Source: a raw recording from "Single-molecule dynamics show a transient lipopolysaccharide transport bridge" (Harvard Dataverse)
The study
The authors film bacteria (inferred to be live Escherichia coli) with one dye-labelled subunit, LptA, B, C, D or E, of the machine that carries LPS from the inner to the outer membrane. Fast recordings serve tracking, slower ones spot lifetimes.

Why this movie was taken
It is one of many recordings in an arabinose series (0, 1, 5, 15, 30) inducing LptC(G153R), a mutant with disrupted binding to LptA. This is dose 15, concentration unknown. '43min' in the file name may be time after induction, but this is not stated. Yellow to white: labelled LptC, anchored in the inner membrane; tag and dye are unknown, and the record does not make clear whether the mutant or another LptC copy is labelled. Blue: one phase-contrast still taken about 80 s earlier, repeated in every frame and possibly offset. TIRF lights only the coverslip side. First 150 of 500 frames, 0.10 s apart, 0 to 15.2 s; no stimulus during filming. Crop 30.7 µm wide, 0.080 µm per pixel, lightly smoothed, static background subtracted, fixed contrast, no bleach or drift correction. Spots may bleach, blink, leave the lit zone or be dye on glass.

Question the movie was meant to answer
How do labelled LptC molecules move when LptC(G153R) is induced at this dose?

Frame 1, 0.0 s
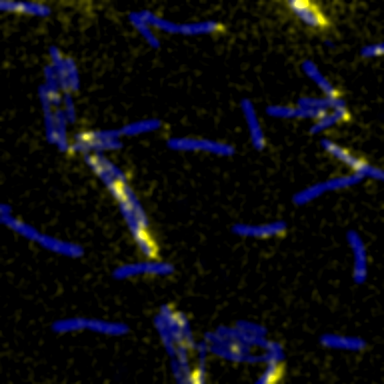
These rod-shaped bacteria, inferred to be *E. coli*, build lipopolysaccharide at the inner membrane and must move it across the periplasm to the cell surface. Known work gives the route: the ABC transporter LptB2FG extracts LPS and passes it to LptC, which is held by a single transmembrane helix. LptC's periplasmic domain hands LPS to LptA, which bridges to LptD/E in the outer membrane. LptC in a complete bridge should be tethered to nearly immobile outer-membrane partners, whereas unbridged LptC, alone or with the transporter, should be freer to diffuse in the inner membrane. G153R weakens the LptC–LptA joint, so its induction could shift molecules toward the mobile state, though which LptC copy carries the dye is unclear.

At the start, labelled LptC is unevenly distributed among cells. Many rods show little or no signal, several carry a faint focus, often near a pole, and a few, including the elongated cell pair or cluster in the close-up, hold bright stretches that probably merge several molecules. This variation may reflect labelling or expression as much as bridge assembly. Some foci sit just beside cell outlines, which the offset still could explain. One frame cannot separate tethered from diffusing LptC; persistence and displacement will be the test.

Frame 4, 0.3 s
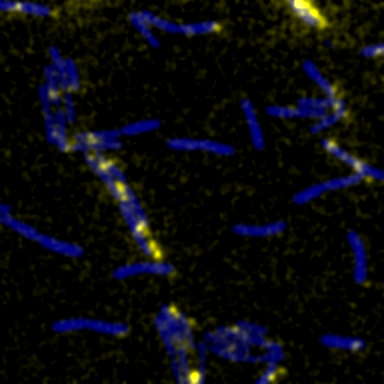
Labelled LptC appears to show two behaviours within 0.3 s: some signal holds its place while some rearranges between frames. In the brightest elongated cell or pair, a mid-length focus stays at nearly the same site throughout, as bridge-tethered LptC would, though slow or confined diffusion, or several molecules overlapping, would look the same over so short a time. Toward one end, the continuous bright stretch resolves into separate foci whose spacing changes from frame to frame, and a new focus brightens near the opposite end. This fits LptC moving in the inner membrane: typical bacterial membrane proteins diffuse a few tenths of a micrometre in 0.1 s. In such a crowded cell, however, blinking can mimic movement.

In the adjoining cell cluster, one bright focus keeps its position for three frames, then drops sharply by 0.3 s, leaving only faint signal. Bleaching, blinking or release with rapid diffusion could each explain that loss, so it is not evidence that a bridge broke.

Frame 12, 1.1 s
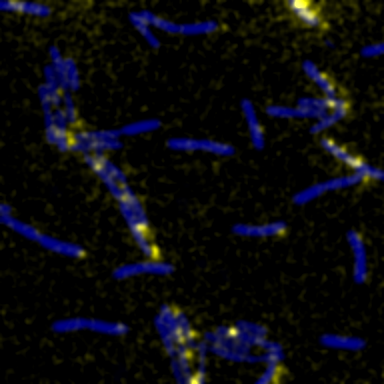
LptC still behaves as a mixed population, and sparse cells now show single foci clearly enough to time. In the rod entering the branched cluster, one focus appears by 0.4 s, holds its site until about 0.8 s and is gone by 1.0 s. A membrane protein diffusing at a typical 0.1 µm²/s would probably wander about 0.4 µm in that time, so this LptC is probably tethered, perhaps through LptA, or strongly confined. Its loss could be bleaching, blinking or release, and dye on glass remains possible.

In the short isolated rod, a focus well off mid-cell persists from 0.6 s to 1.1 s while a second, nearer mid-cell, fades sooner. The outline is probably offset, so which foci are truly polar is uncertain.

In the elongated cell or pair, the first mid-length focus fades by about 0.5 s and another, roughly 0.9 µm further along, takes over. Both were lit from 0.2 to 0.4 s, so no molecule jumped. The second stays within about 0.2 µm from 0.6 to 1.1 s while dimming, as tethered LptC would, although several molecules could share the site. G153R's effect needs other doses for comparison.

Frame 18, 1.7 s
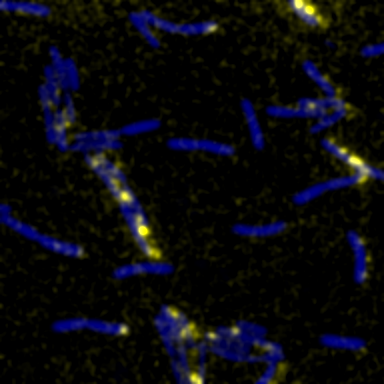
Some labelled LptC now stays in place longer than free diffusion would favour, while neighbouring signal keeps rearranging. In the elongated cell or pair, the focus set back from one end remains within roughly 0.2 µm from 1.3 to 1.7 s. A single protein at the typical diffusion rate used earlier would probably wander about 0.4 µm, so bridge tethering or confinement is plausible, although several overlapping molecules could also fix this position.

The mid-length focus brightens by 1.4 s, dims at 1.6 s and returns at the same site, as does a focus in the outer part of a sparse rod that dims at 1.4 s. Blinking of retained LptC explains this more simply than release and recapture, so loss of signal is a poor measure of bridge lifetime.

Between the adjoining lower clusters, one LptC focus creeps about 0.5 µm between 1.3 and 1.7 s, fitting a mobile inner-membrane molecule, though signal there is crowded. Mixed behaviour therefore persists at this dose; it does not by itself show a G153R effect.

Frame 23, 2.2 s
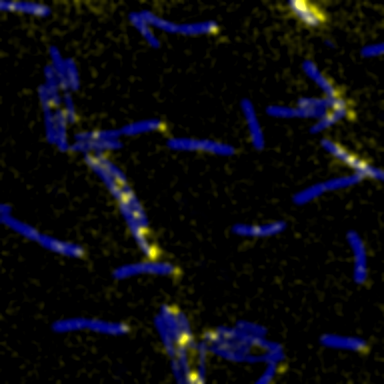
LptC still fits a mix of retained and mobile molecules, and two retained sites stand out. The mid-length focus in the elongated cell or pair stays within about 0.2 µm from 1.7 to 2.2 s, dimming late. One in the lower cluster holds its site from 1.8 s and brightens. That fits bridge tethering or confinement, while signal between the clusters still rearranges.

The set-back focus dims at 1.9 s, is faint at 2.0 s and partly returns at 2.1 s, while the pole brightens sharply at 1.9 s. The same LptC is unlikely to have moved between them: about 2 µm in 0.1 s would need diffusion roughly a hundredfold faster than the typical rate. Blinking, or a local gathering of several molecules, is more likely.

New foci appear at 2.1 s at the ends of two rods and remain at 2.2 s. Several end foci lie just past their outlines on the same side, which favours the image offset over dye on glass.

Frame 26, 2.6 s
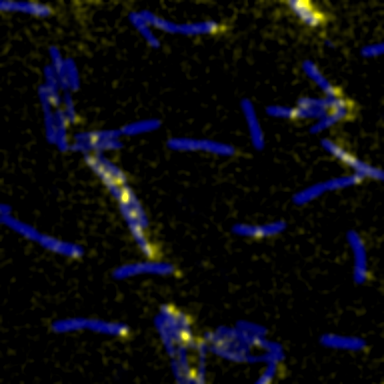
LptC is held for nearly a second at one site, while other sites gain or lose signal within a frame or two. In the elongated cell or pair, the mid-length focus stays within about 0.1 µm and brightens. Since 1.7 s, free diffusion at the typical rate would probably have carried a single molecule about 0.6 µm. A dimmer neighbour also holds its place. These are the best candidates for bridge-tethered LptC, although a cluster or other confinement remains possible.

The set-back and polar foci are both bright at 2.3 s, so they contain at least two labelled molecules, supporting the view that no single LptC hopped between them. The set-back focus fades by 2.4 s and the pole by 2.6 s. The lower cluster's retained focus dims, then returns nearby at 2.6 s, which fits blinking or replacement.

Among sparse rods, one end focus brightens and persists, while two others fade in place. Those losses could be bleaching, blinking or release, so they cannot be assigned to G153R.

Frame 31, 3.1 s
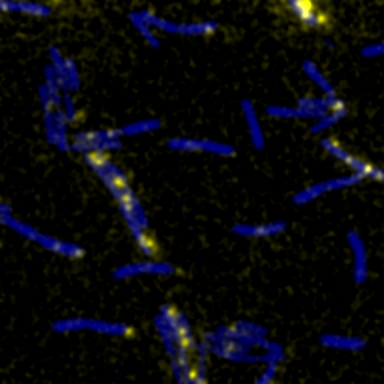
LptC leaves its mid-length site only briefly. In the elongated cell or pair, the long-held focus sits about 0.3 µm off its usual place at 2.8 s, and signal is back at that place, dimmer, by 3.1 s. A loosely confined molecule could make such an excursion, and so could a second molecule overlapping the first; lasting escape from a tether does not fit. A neighbour about 1.4 µm away stays within about 0.1 µm from 2.8 s, making it a tether candidate too, along with a steady focus deeper in the lower cluster.

Higher in that cluster, signal favours alternate sites about 0.7 µm apart until both are lit by 2.9 s, so at least two LptC molecules contribute, and the "return nearby" noted at 2.6 s was probably partly replacement.

An end focus in a sparse rod dims, recovers and drifts about 0.4 µm toward its pole. If it is one molecule, persistence here reflects slow or polar-confined diffusion rather than a fixed bridge. None of this isolates G153R's effect.

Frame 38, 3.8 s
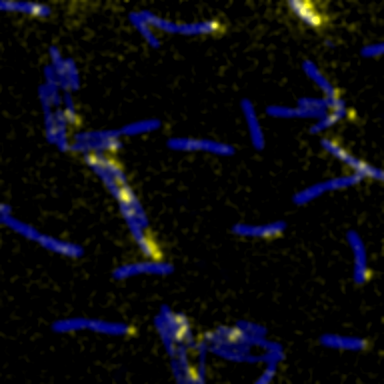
LptC keeps both behaviours, and a sparse cell now shows them side by side. In a short curved rod, two foci are lit at 3.3 s. The one nearer the end stays within about 0.3 µm to 3.8 s, while the other, dimmer after 3.3 s, moves about 0.7 µm toward it. These are separate molecules, and the second looks like mobile inner-membrane LptC approaching one that is held or slow.

Another rod's end focus stays within about 0.25 µm from 3.1 to 3.8 s, when free diffusion at the typical rate would probably carry it about 0.5 µm. Tethering, polar confinement or dye on glass could hold it. A further end focus creeps about 0.5 µm toward its pole and brightens, as slow or ordinary membrane diffusion would allow.

In the elongated cell or pair, one mid-length focus holds within about 0.2 µm while signal beside it closes in and merges by 3.8 s. That suggests mobile LptC passing a retained site, though blinking could mimic it. The deeper lower-cluster focus holds within about 0.1 µm but dims at 3.8 s, which strengthens the tether reading there. G153R's contribution remains untested.

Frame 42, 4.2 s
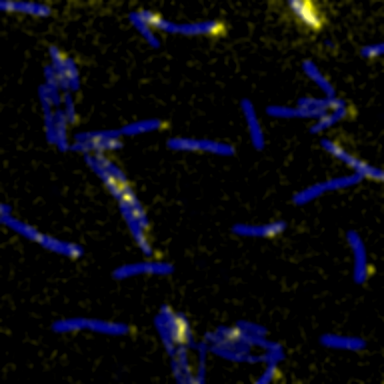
LptC shows its clearest contrast yet between retained and mobile molecules. In the elongated cell or pair, the mid-length focus peaks at 3.9 s, then dims but holds within about 0.2 µm through 4.2 s. One molecule at this site probably departed, bleached or blinked while another stayed, so tethering remains plausible. A neighbouring focus drifts away by about 0.5 µm from 3.9 to 4.1 s, which supports mobile LptC passing a retained site.

In a sparse rod, a focus advances about 0.9 µm toward the pole in 0.4 s. With few competing spots, this is the best candidate for one freely diffusing LptC; it outpaces the typical rate used earlier, although one track cannot measure diffusion.

The bright polar stretch of the elongated cell falls to a small terminal focus between 4.0 and 4.2 s. Several molecules probably bleached, blinked or dispersed, since a single stable cluster would not fade so unevenly. Two end foci in other rods persist while a third fades in place. G153R's effect still needs the other doses.

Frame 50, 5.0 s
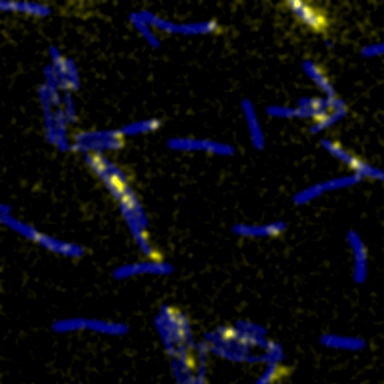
LptC again shows retained and moving molecules, now side by side in the elongated cell or pair. One mid-length focus stays within about 0.25 µm from 4.2 to 5.0 s, when free diffusion at the typical rate would probably carry it about 0.6 µm. Bridge tethering remains plausible, although brightness changes and crowding allow turnover of molecules at one site. Nearer the pole, another focus shifts about 0.6 µm poleward from 4.5 to 4.9 s, as mobile inner-membrane LptC could. The terminal focus dims at 4.9 s and recovers at 5.0 s while this neighbour stays lit, so blinking or another molecule better explains the return.

A faint focus along a sparse, curved rod also largely keeps its place, which polar confinement cannot explain. In the branched lower cluster, one focus shifts about 0.5 µm before 4.6 s, then wanders within about 0.3 µm. Slow diffusion would look the same, so this is not evidence of capture by a bridge. None of this isolates G153R's effect.

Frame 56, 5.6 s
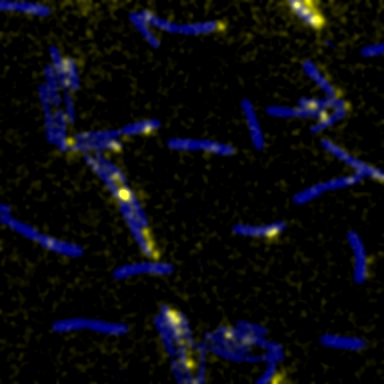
LptC stays at the mid-length site of the elongated cell or pair throughout this interval. A neighbour about 1.1 µm away is as bright or brighter at first, but both sites are lit from 5.0 to 5.4 s, so no single molecule jumped when the mid-length site became the brightest. That site keeps signal within about 0.4 µm and brightens strongly by 5.5 s, with its centre pulled toward the neighbour as the neighbour dims. Mobile LptC probably joined retained LptC there, although blinking could do the same.

In the branched lower cluster, one focus dims at 5.2 s and recovers in place, fitting blinking of retained LptC.

The rod arm beside the elongated cell gives a clear mobile track: one bright focus moves about 0.7 µm inward from its end between 5.0 and 5.6 s, in small steps mostly in the same direction. Slow inner-membrane diffusion explains that, and nothing suggests capture. In the short curved rod, a focus brightens at 5.2 s and stays within about 0.3 µm to 5.6 s, which slow diffusion would also allow. G153R's effect remains unresolved.

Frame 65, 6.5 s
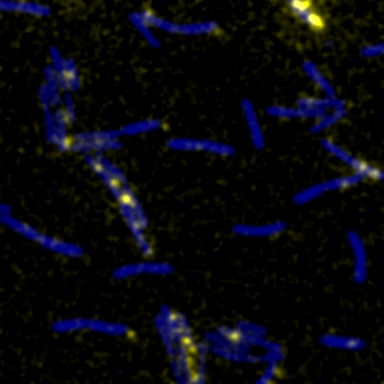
LptC persists and is then lost in a sparse cell. In the short curved rod, a focus lying between mid-cell and the end stays within about 0.4 µm from 5.6 to 6.3 s. A single molecule diffusing at the typical rate would probably cover about 0.5 µm, so this only weakly favours a tether; it is too far from the pole for polar confinement to explain. It is still bright at 6.3 s, about half as bright at 6.4 s and barely visible at 6.5 s. Bleaching, blinking, or LptC speeding up or leaving the lit zone could each explain that.

In the elongated cell or pair, the bright mid-length signal shifts about 0.3 µm, mostly before 6.1 s, then holds within roughly 0.1 µm as it dims. Loss of one overlapping molecule could move the combined centre without a tether moving. Its terminal stretch fades sharply by 5.9 s.

In the branched lower cluster, a focus dims at 6.2 s and recovers in place by 6.4 s while a second focus, about 1 µm away at 6.3 s, closes on it. At least two LptC molecules contribute, and by 6.5 s their signals have probably merged. G153R's contribution stays untested.

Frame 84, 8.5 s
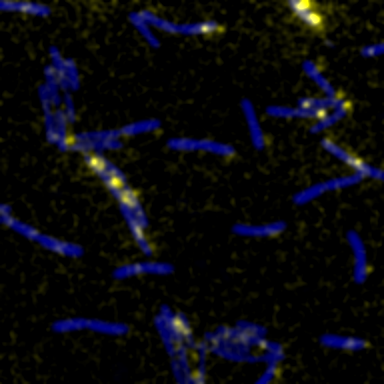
LptC's hold at the mid-length site of the elongated cell or pair now clearly outlasts anything free diffusion would produce. The focus stays within about 0.1 µm from 6.5 to 8.5 s, dimming and spreading at the end, when free diffusion at the typical rate would probably carry a single molecule about 0.9 µm. The same place has been occupied in almost every frame since about 0.5 s. Its changing brightness suggests more than one LptC molecule uses the site, held by bridges or another immobile structure; dye stuck beneath the cell is the main alternative. Its neighbour, about 1.5 µm away, wanders within roughly 0.4 µm, dims at 7.1 s and brightens by 8.2 s, so it is less firmly held.

Toward the end of the cell, LptC signal strengthens at 7.1 s, rearranges and fades by 8.5 s, more like a mobile or blinking pool.

In a sparse rod, a focus moves about 0.7 µm inward from the end between 6.5 and 7.0 s, then stays within about 0.2 µm and weakens by 7.5 s. This looks like slow diffusion with a pause. Whether G153R reduces the retained share is untested.

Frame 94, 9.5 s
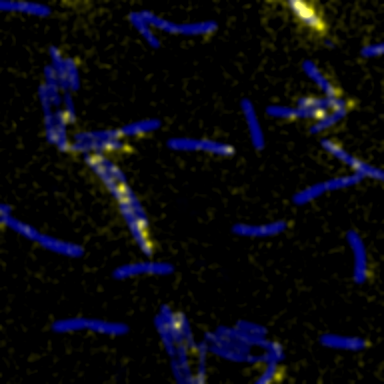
LptC stays at the mid-length site of the elongated cell or pair: after broadening at 8.6 s, the focus is compact again by 8.7 s and remains within about 0.2 µm to 9.5 s, though dimmer then. The hold therefore continues, and its brightness changes fit blinking or exchange of molecules. Its neighbour behaves differently. It stretches and splits into two foci by 9.1 s, which move apart to about 1 µm by 9.4 s, so at least two mobile LptC molecules were overlapping there. A bright focus at the far end of this cell holds within about 0.2 µm from 8.8 to 9.4 s, while several foci light the opposite end, too many to link.

Sparse cells give cleaner contrasts. One rod's off-centre focus stays within about 0.4 µm from 8.7 to 9.5 s, against the roughly 0.6 µm expected at the typical diffusion rate, so slow diffusion or tethering is possible. In another short rod, a focus away from the poles lingers, shifts about 0.8 µm along the cell between 9.0 and 9.3 s, then disappears, as one mobile LptC could before bleaching or leaving the lit zone. G153R's share remains unknown.

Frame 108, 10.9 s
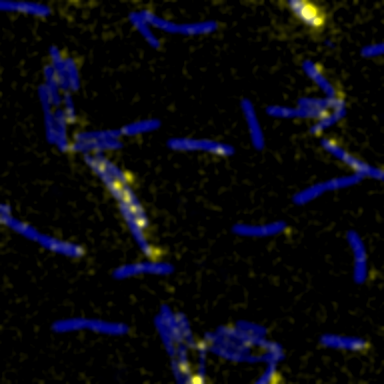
LptC in the elongated cell or pair still occupies the long-held mid-length site, within about 0.2 µm from 10.0 to 10.9 s, while signal about 0.6 µm away comes and goes. Farther along the same cell, another focus wanders within about 0.5 µm. The first fits tethering or several molecules sharing one place; the second does not require a tether. Mobile molecules still mix with or pass retained ones.

In the small curved rod, a focus near mid-cell varies in brightness within about 0.4 µm from 10.0 to 10.7 s, when free diffusion at the typical rate would probably carry a single molecule about 0.5 µm. Polar confinement cannot explain it, but slow diffusion can, so it is weak evidence of a bridge. An end focus about 2 µm away is also lit at 10.2 and 10.7 s, so at least two molecules contribute.

In the upper bent rod or pair, an end focus vanishes by 10.3 s and returns faintly at the same place by 10.7 s, fitting blinking or replacement. G153R's effect stays untested.

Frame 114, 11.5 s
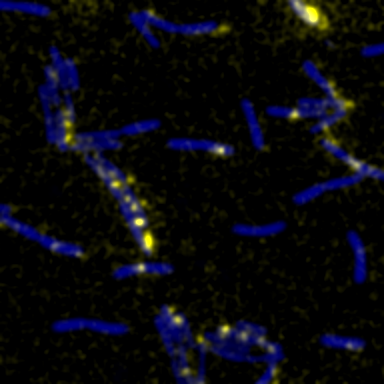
LptC again shows retention away from a pole, now in a second sparse cell. In the short rod just beyond the tip of the elongated cell or pair, a faint mid-rod focus at 11.0 s is bright by 11.2 s and stays within about 0.4 µm to 11.5 s, though that is roughly what the typical diffusion rate allows for 0.5 s. This is therefore weaker evidence of tethering than a tight hold would be.

In the elongated cell or pair, one focus varies in brightness but stays within about 0.2 µm for 0.6 s, when about 0.5 µm would be expected; tethering or overlapping molecules could explain it. The terminal focus fades by 11.2 s, then bright signal builds about 1 µm inward by 11.5 s, fitting arrival, blinking or replacement better than a tracked step.

Another rod's off-end focus persists throughout, while its neighbour shows a clear focus mainly at 11.3 s, as fast-moving or blinking LptC would. An end focus in the upper bent cell reappears at 11.3 s, favouring recurrent occupancy or blinking. G153R's effect stays untested.

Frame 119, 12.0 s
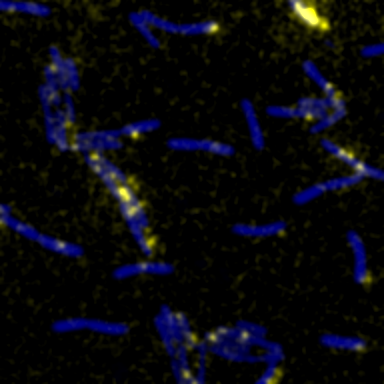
LptC now leaves a place it had held in the elongated cell or pair. The brightest focus keeps within about 0.3 µm to 11.6 s, then moves about 1 µm along the cell in steps of 0.2 to 0.5 µm by 12.0 s, and its former place goes dark. One molecule released from a tether or pause would look like this, although it heads toward signal already present, so merging or replacement cannot be excluded. The long-held mid-length site lies beyond and stays occupied. Near the terminus, signal dims by 11.7 s and partly returns, which favours blinking or new arrivals.

In the short rod just beyond this cell, the focus dims and recovers while drifting steadily along the rod, about 0.6 µm since 11.0 s. That matches the roughly 0.6 µm expected from diffusion at the typical rate over the same second, so it is better read as slow mobile LptC than as a bridge.

In the upper bent cell, the end focus persists while drifting roughly 0.8 µm inward, as mobile LptC could. Another sparse rod's focus creeps about 0.5 µm inward and is nearly lost by 12.0 s. G153R's effect stays untested.

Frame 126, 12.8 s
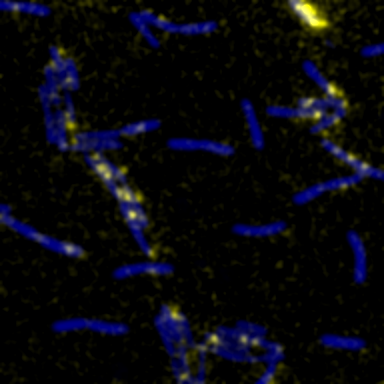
LptC in the short rod beyond the elongated cell or pair continues to look mobile. Its focus is lost by 12.1 s. Signal returns at 12.4 s about 0.6 µm further along the rod, in the direction of the earlier drift, peaks at 12.5–12.6 s and fades by 12.8 s without moving further. One blinking, diffusing molecule would do this, though replacement cannot be excluded; a single fixed tether would not.

A focus in the sparse curved rod shifts about 0.6 µm along the cell by 12.5 s, then stays within roughly 0.2 µm to 12.8 s. It stops well short of the pole, where a separate faint focus is lit, so polar confinement is unlikely. Bridge capture or a chance pause in diffusion could explain so short a stop. The upper bent cell's end focus fades by 12.4 s, through bleaching, blinking or departure.

In the elongated cell or pair, two mid-length sites remain occupied within about 0.3 µm while trading brightness, favouring retained, blinking or replaced LptC. A lower-cluster focus brightens at 12.2 s and largely holds. G153R's effect stays untested.

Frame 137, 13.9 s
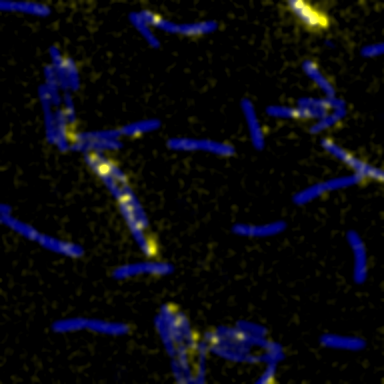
LptC holds most tightly at the long-occupied mid-length site of the elongated cell or pair, staying within about 0.2 µm from 13.0 to 13.9 s. At the edge of the lower cluster, one focus also flickers within about 0.2 µm for most of 12.8 to 13.9 s, when free diffusion at the typical rate would probably carry a single molecule about 0.7 µm. Bridge tethering is plausible at both, although replacement or dye on glass could also fix a site.

Signal nearer the pole splits and rearranges, as mobile or blinking LptC would. Toward the opposite end of the cell, a site brightens from 13.3 s within about 0.4 µm, probably through new arrivals or dyes recovering. The terminal focus peaks at about 13.2 s, dims and returns, fitting recurrent occupancy or blinking.

A sparse rod dark at 12.8 s gains an off-centre focus by 13.0 s. It stays within about 0.4 µm to 13.7 s and is gone by 13.9 s. It probably lies more than 1 µm from the pole, so polar confinement is unlikely; tethering or slow diffusion could keep it there, and bleaching, blinking or release could end it. G153R's effect stays untested.

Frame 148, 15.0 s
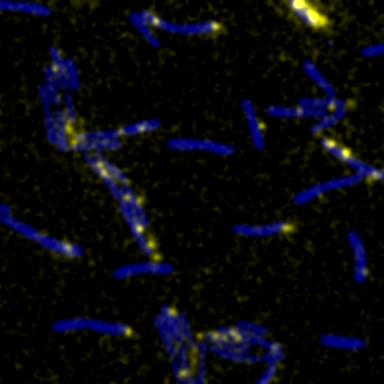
LptC keeps its tight hold at the long-occupied mid-length site of the elongated cell or pair. The focus stays within about 0.1 µm from 13.9 to 14.8 s, when free diffusion at the typical rate would probably carry a single molecule about 0.6 µm, then halves in brightness by 15.0 s without moving. Loss of one dye while another remains would look like this, so several tethered molecules may share the place. Near the opposite end from the terminal focus, a very bright focus is lost by 14.1 s, leaving diffuse, rearranging signal; molecules probably dispersed, bleached or blinked.

Two sparser rods retain LptC away from their poles. In the arm beside the elongated cell or pair, a focus stays within about 0.4 µm until 14.8 s. In the small isolated rod, once the image offset is allowed for, one stays within about 0.1 µm from 14.5 to 15.0 s, where diffusion would probably give about 0.4 µm. Polar confinement cannot explain either, though dye on glass could. New end foci at 15.0 s in two rods fit arrival or dye recovery.

At this dose LptC remains both retained and mobile; G153R's effect needs the other doses.

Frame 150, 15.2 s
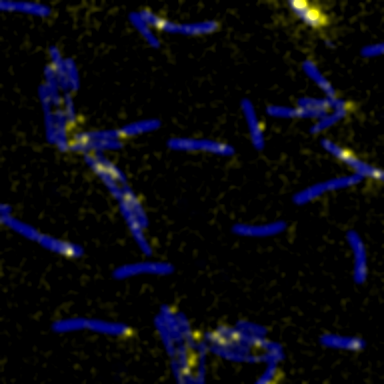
LptC turns over quickly at several cell ends while a few sites away from the poles stay occupied. One end focus that was new at 15.0 s, on a short curved rod, is nearly gone by 15.1 s, and the terminal foci of the elongated cell or pair collapse in the same step. So brief a stay fits mobile LptC passing through, or blinking, better than a lasting bridge.

In another rod, the focus near the end fades by 15.2 s while its neighbour, about 1.6 µm away, stays put, so those molecules were lost independently. Beside the small isolated rod, LptC has now held within about 0.2 µm since 14.5 s, when free diffusion at the typical rate would probably carry it about 0.5 µm. Tethering or dye on glass could explain that. In the upper bent cell, a focus advances about 0.5 µm along the cell in 0.2 s, as diffusing LptC could.

The recording viewed ends with both behaviours present; G153R's effect remains untested.

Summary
LPS leaves the inner membrane through LptB2FG and passes through LptC to LptA, which bridges to LptD/E in the outer membrane. LptC in a bridge should barely move; unbridged LptC should diffuse in the inner membrane. In another system, inner-membrane TolA slows to outer-membrane-like mobility once a colicin links it across the envelope (PMC5852019).

Most LptC that could be followed was slow but mobile. In the sparse rods its mean squared displacement grew almost linearly for 0.8 s, at about 0.06 µm²/s, below the 0.13 and roughly 0.4 µm²/s reported for two other E. coli inner-membrane proteins (PMC4276291). Such molecules wander about 0.35 µm in 0.5 s, so many short "holds" within 0.3–0.4 µm need no tether. Two places were tighter. One mid-length site in the elongated cell or pair was occupied in 97% of frames, spread only about 0.1 µm; the holds seen there from 1.7 s to 14.8 s are one site. A focus in the small isolated rod stayed within about 0.1 µm from 14.5 to 15.2 s. Clear movers included a 0.9 µm advance near 4 s, a 0.7 µm inward drift at 5.0–5.6 s, and a 1 µm shift at 11.6–12.0 s from a place held for over a second. Signal fell over 15 s but did not vanish, so bleaching was incomplete, and spot lifetimes are not bridge lifetimes.

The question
The movie answers this partly. At this dose most followed LptC diffuses slowly, and a minority is immobile. Comparison with other recordings suggests a G153R effect. Tight stretches (eight detections, usually about 0.8 s, spread below 0.1 µm) made up 14–25% in two uninduced recordings, against 6–12% in three at dose 15 and 8–12% in one at dose 30; this order held under every tracking setting tried. Typical diffusion was similar in all (about 0.05–0.06 µm²/s), so the difference lies in the immobile minority, as fewer LptC–LptA bridges would predict. This is suggestive, not proof: recordings are few, tracks are not independent, and slow diffusion alone can give a tight share as large as that seen at dose 15. Tracking also misses or underestimates molecules faster than about 0.1 µm²/s. Dye stuck on glass was seen in several recordings and could inflate the uninduced share, and the labelled copy is unclear. Doses 1 and 5 were not compared.

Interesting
1. One mid-length site stays occupied almost throughout while its brightness changes, so several LptC molecules may share it. It could be a cluster of bridges, another immobile structure, or dye beneath the cell. The persistence is certain, the cause is not. Test: co-image LptD there and follow stepwise bleaching.

2. Several sparse rods show LptC mainly toward one end. Older outer-membrane proteins segregate toward poles in growing E. coli (PMC9242858), so bridges might accumulate there. But in five of seven isolated rods the foci lie toward the same side of the field, and the cell image is offset by roughly 0.6–0.9 µm in most, so uneven lighting could contribute; confidence in a polar preference is low. Test: track pole age, register the images, and compare with a freely diffusing membrane protein.

3. LptC signal varies greatly between cells: a few hold bright stretches, others single foci. The timing of arabinose switching varies from cell to cell (PMC3935871), but labelling or unresolved neighbours could contribute. The variation is clear, its cause unknown. Test: measure induction with a reporter and relate it to LptC counts and mobility in each cell.

